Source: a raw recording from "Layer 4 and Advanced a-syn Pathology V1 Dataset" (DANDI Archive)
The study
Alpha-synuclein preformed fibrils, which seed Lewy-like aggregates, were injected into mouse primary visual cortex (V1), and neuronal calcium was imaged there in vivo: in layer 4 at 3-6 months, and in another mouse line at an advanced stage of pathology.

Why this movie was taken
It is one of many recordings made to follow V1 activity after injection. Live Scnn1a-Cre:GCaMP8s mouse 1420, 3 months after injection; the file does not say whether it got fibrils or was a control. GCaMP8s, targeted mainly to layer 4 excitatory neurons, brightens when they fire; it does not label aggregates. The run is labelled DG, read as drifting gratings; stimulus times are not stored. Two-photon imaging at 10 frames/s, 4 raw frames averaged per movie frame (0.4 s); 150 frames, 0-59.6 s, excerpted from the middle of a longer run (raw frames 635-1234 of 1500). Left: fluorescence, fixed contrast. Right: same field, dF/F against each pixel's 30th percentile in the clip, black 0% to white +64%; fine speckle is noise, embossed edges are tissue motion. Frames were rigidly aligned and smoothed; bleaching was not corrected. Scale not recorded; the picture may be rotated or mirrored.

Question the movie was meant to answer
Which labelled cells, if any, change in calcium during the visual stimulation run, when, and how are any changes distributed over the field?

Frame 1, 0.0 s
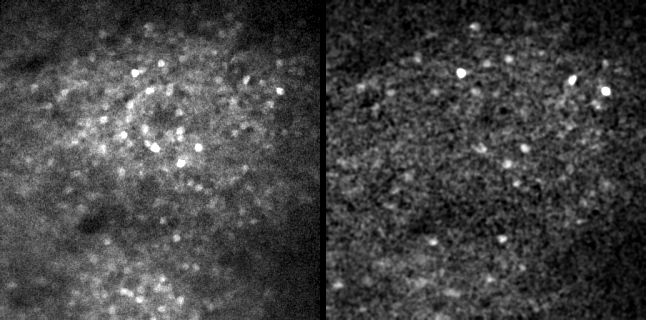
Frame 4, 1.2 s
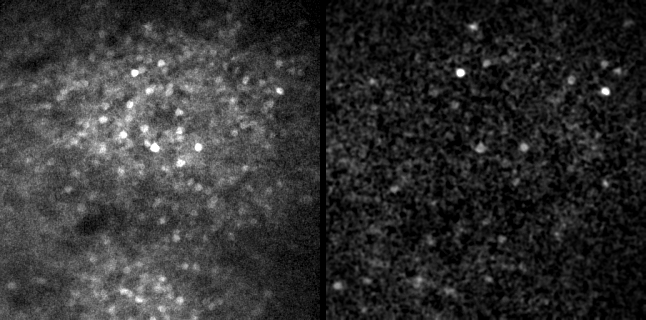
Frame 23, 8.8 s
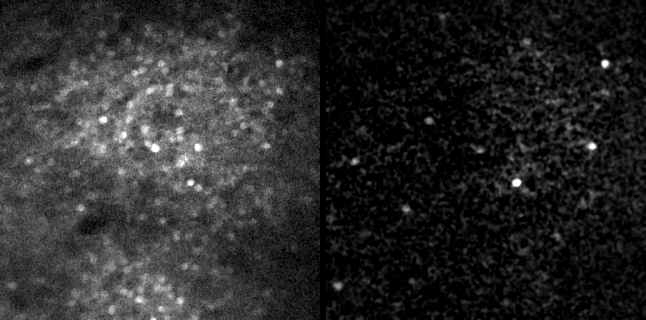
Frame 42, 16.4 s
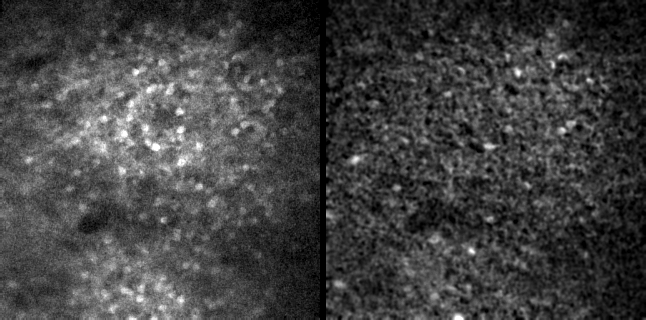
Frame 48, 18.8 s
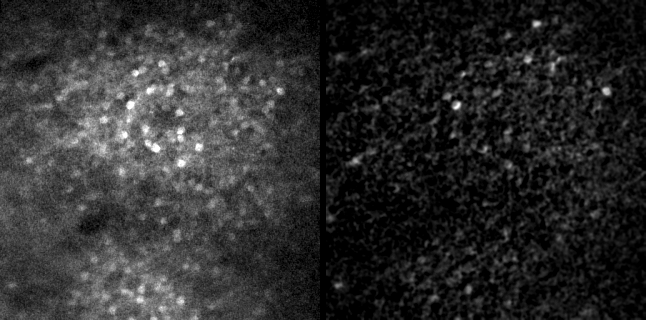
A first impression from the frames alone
One soma stays modestly active across different population states, goes silent for about 20 s, then returns. Seen: the same spot is raised at 0.0-1.6, 6.8-10.0, 13.6-18.8, 23.6 and 25.2-27.6 s. At 10.0 and 13.6 s almost nothing else stands out. It is hard to find from about 28.8 s to the mid-40s and is visible again at 48.8-54.8 s. The notes follow strong, brief responders and do not describe this cell. Known: steady moderate GCaMP signal can reflect frequent low-rate spiking or raised resting calcium. Inference: it may fire tonically or with weak selectivity, switching on a tens-of-seconds scale that does not match single gratings. Hyperactivity linked to pathology is only a guess, since treatment is unknown. Only sampled frames were compared, and the cell lies near the edge, where residual shifts matter.

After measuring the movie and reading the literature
One neuron stays on, goes quiet, then returns
In a one-minute recording from mouse visual cortex, 1 of 257 measured spots, a nerve cell, stayed active for about 29 seconds, fell silent for about 17 seconds while many neighbours were also quieter, and came back as they revived.

What caused the silence cannot be tested here: stimulus times, running and treatment are not stored. What can be tested is whether it happened, and it did.

The soma near the lower left edge (x=11, y=284) is raised by about 40% from 0 to 28.8 s, drops at 28.4-29.2 s, decays to zero, and returns at 46.4-47.2 s. The silence lasts about 17 s, not quite the 20 s first reported. Half-pixel residual shifts hardly track the trace, the soma is not clipped, and eight dummy spots nearby change by less than 2 units while the soma changes by 20. Averaging four frames cannot create such a gap. The excerpt does hide how long the cell had been active before the clip.

In this movie it is 1 of 257: the longest active run, 31 s against 16.8 s for the next, and the clearest single silent window when every cell is given its own best window. It is not unique in the dataset. The same strict test finds 2 of 225 cells in one spontaneous run and none of 919 in the other four movies; looser versions, with runs and gaps of 10 s, occur in all five other movies. The cell itself could not be found in the mouse's other runs, whose fields do not match.

The first interpretation needs narrowing. "Tonic" is doubtful, because the cell has five clear troughs while on. It is also not independent of the population. Active ROIs fall from about 33 to 13 in the gap, and both switches coincide with population steps. I had read its level at matched population activity (0.34 against 0.05) as a raised floor. That does not hold: the low-activity moments in the first epoch are short, and the cell's own slow decay explains its level there. What remains is that two population bouts during the gap did not drive it (0 of 2), and that its correlation with the population, 0.56 in the first epoch, is absent within the gap and weak, 0.22, after the return.

The best account, about 60%, is a strongly active neuron following slow network or behavioural state; running or arousal is inferred. A block of unfavourable stimuli (25%) would also fit, and explains the two ignored bouts well. A pathological calcium change is not testable.

No source paper was found. The nearest work opened, PMC5030095, already shows state modulation of layer 4 excitatory cells, and PMC5289925 its variety between V1 cells. What is left is one well-measured example, worth rechecking only with stimulus and running records.

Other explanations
1. Stimulus-block effect (25%): the gap could be non-preferred or blank stimuli. For: the population is quieter too, a second cell (x=28, y=160) shares the gap (r=0.76), and two population bouts fail to drive the cell, as expected of a tuned cell. Against: long for single gratings; no clean rhythm (peaks at 3.5-4 s hold about 11% of fast power each). Cannot be excluded without stimulus times.
2. Cell-autonomous two-level activity, or slow resting-calcium shift, including pathology-related (8%). For: silence during the two population bouts; a decay of about 3.6 s against an indicator half-decay of about 200 ms. Against: switch times match population steps; gradually declining firing would also look slow; the raised floor is explained by slow decay. Treatment unknown.
3. Focus, shift, bleaching, display scaling (under 3%): argued against by checks and by recovery; true z shift was not measured.
4. Neuropil contamination (under 2%): ring changes by a few units, soma excess by 20.
Remaining few percent: other.

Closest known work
Nearest: PMC5030095 (passages opened): layer 2/3 and layer 4 excitatory neurons in V1 change activity with locomotion, in gratings and in darkness. Same: layer and per-cell state modulation. Differs: running measured, GCaMP6f, not an alpha-synuclein study. Left as new: only one unexplained time course, one cell with one 17 s silence.
PMC5289925 (passages opened): V1 cells differ in locomotion correlation (-0.30 to 0.81), stable over 14 days. Differs: behaviour recorded; no single-cell silent epochs in passages read.
PMC8376248 (passages opened): example V1 layer 2/3 cells with positive and negative locomotion correlation. Differs: layer.
PMC8643497 (passages opened): PFF-seeded mice have more spontaneous activity and unchanged transient kinetics in S1 layer 2/3. Differs: area, seeding site, age, known treatment.
PMC10060165 (passages opened): jGCaMP8s half-decay about 200 ms in mouse brain.

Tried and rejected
Displacement, focus proxy, clipping, neuropil and dummy ROIs as causes. Threshold choice as the reason for its rank. Epoch coefficient in a check (rank 1, 9 cells above 0.1): its window came from this cell's own trace, so it was circular; replaced by own-window fits for every cell in six movies. Raised floor as evidence for two levels: withdrawn, explained by slow decay. Two-exponential decay: little better than one (squared error 0.028 against 0.033). Field matching to the other mouse-1420 movies: failed; magnification changes were not tried. Averaging four frames (0.4 s) cannot make a 17 s gap, but it hides single spikes; the excerpt cuts off the start of the first active period and whatever follows the final fall.

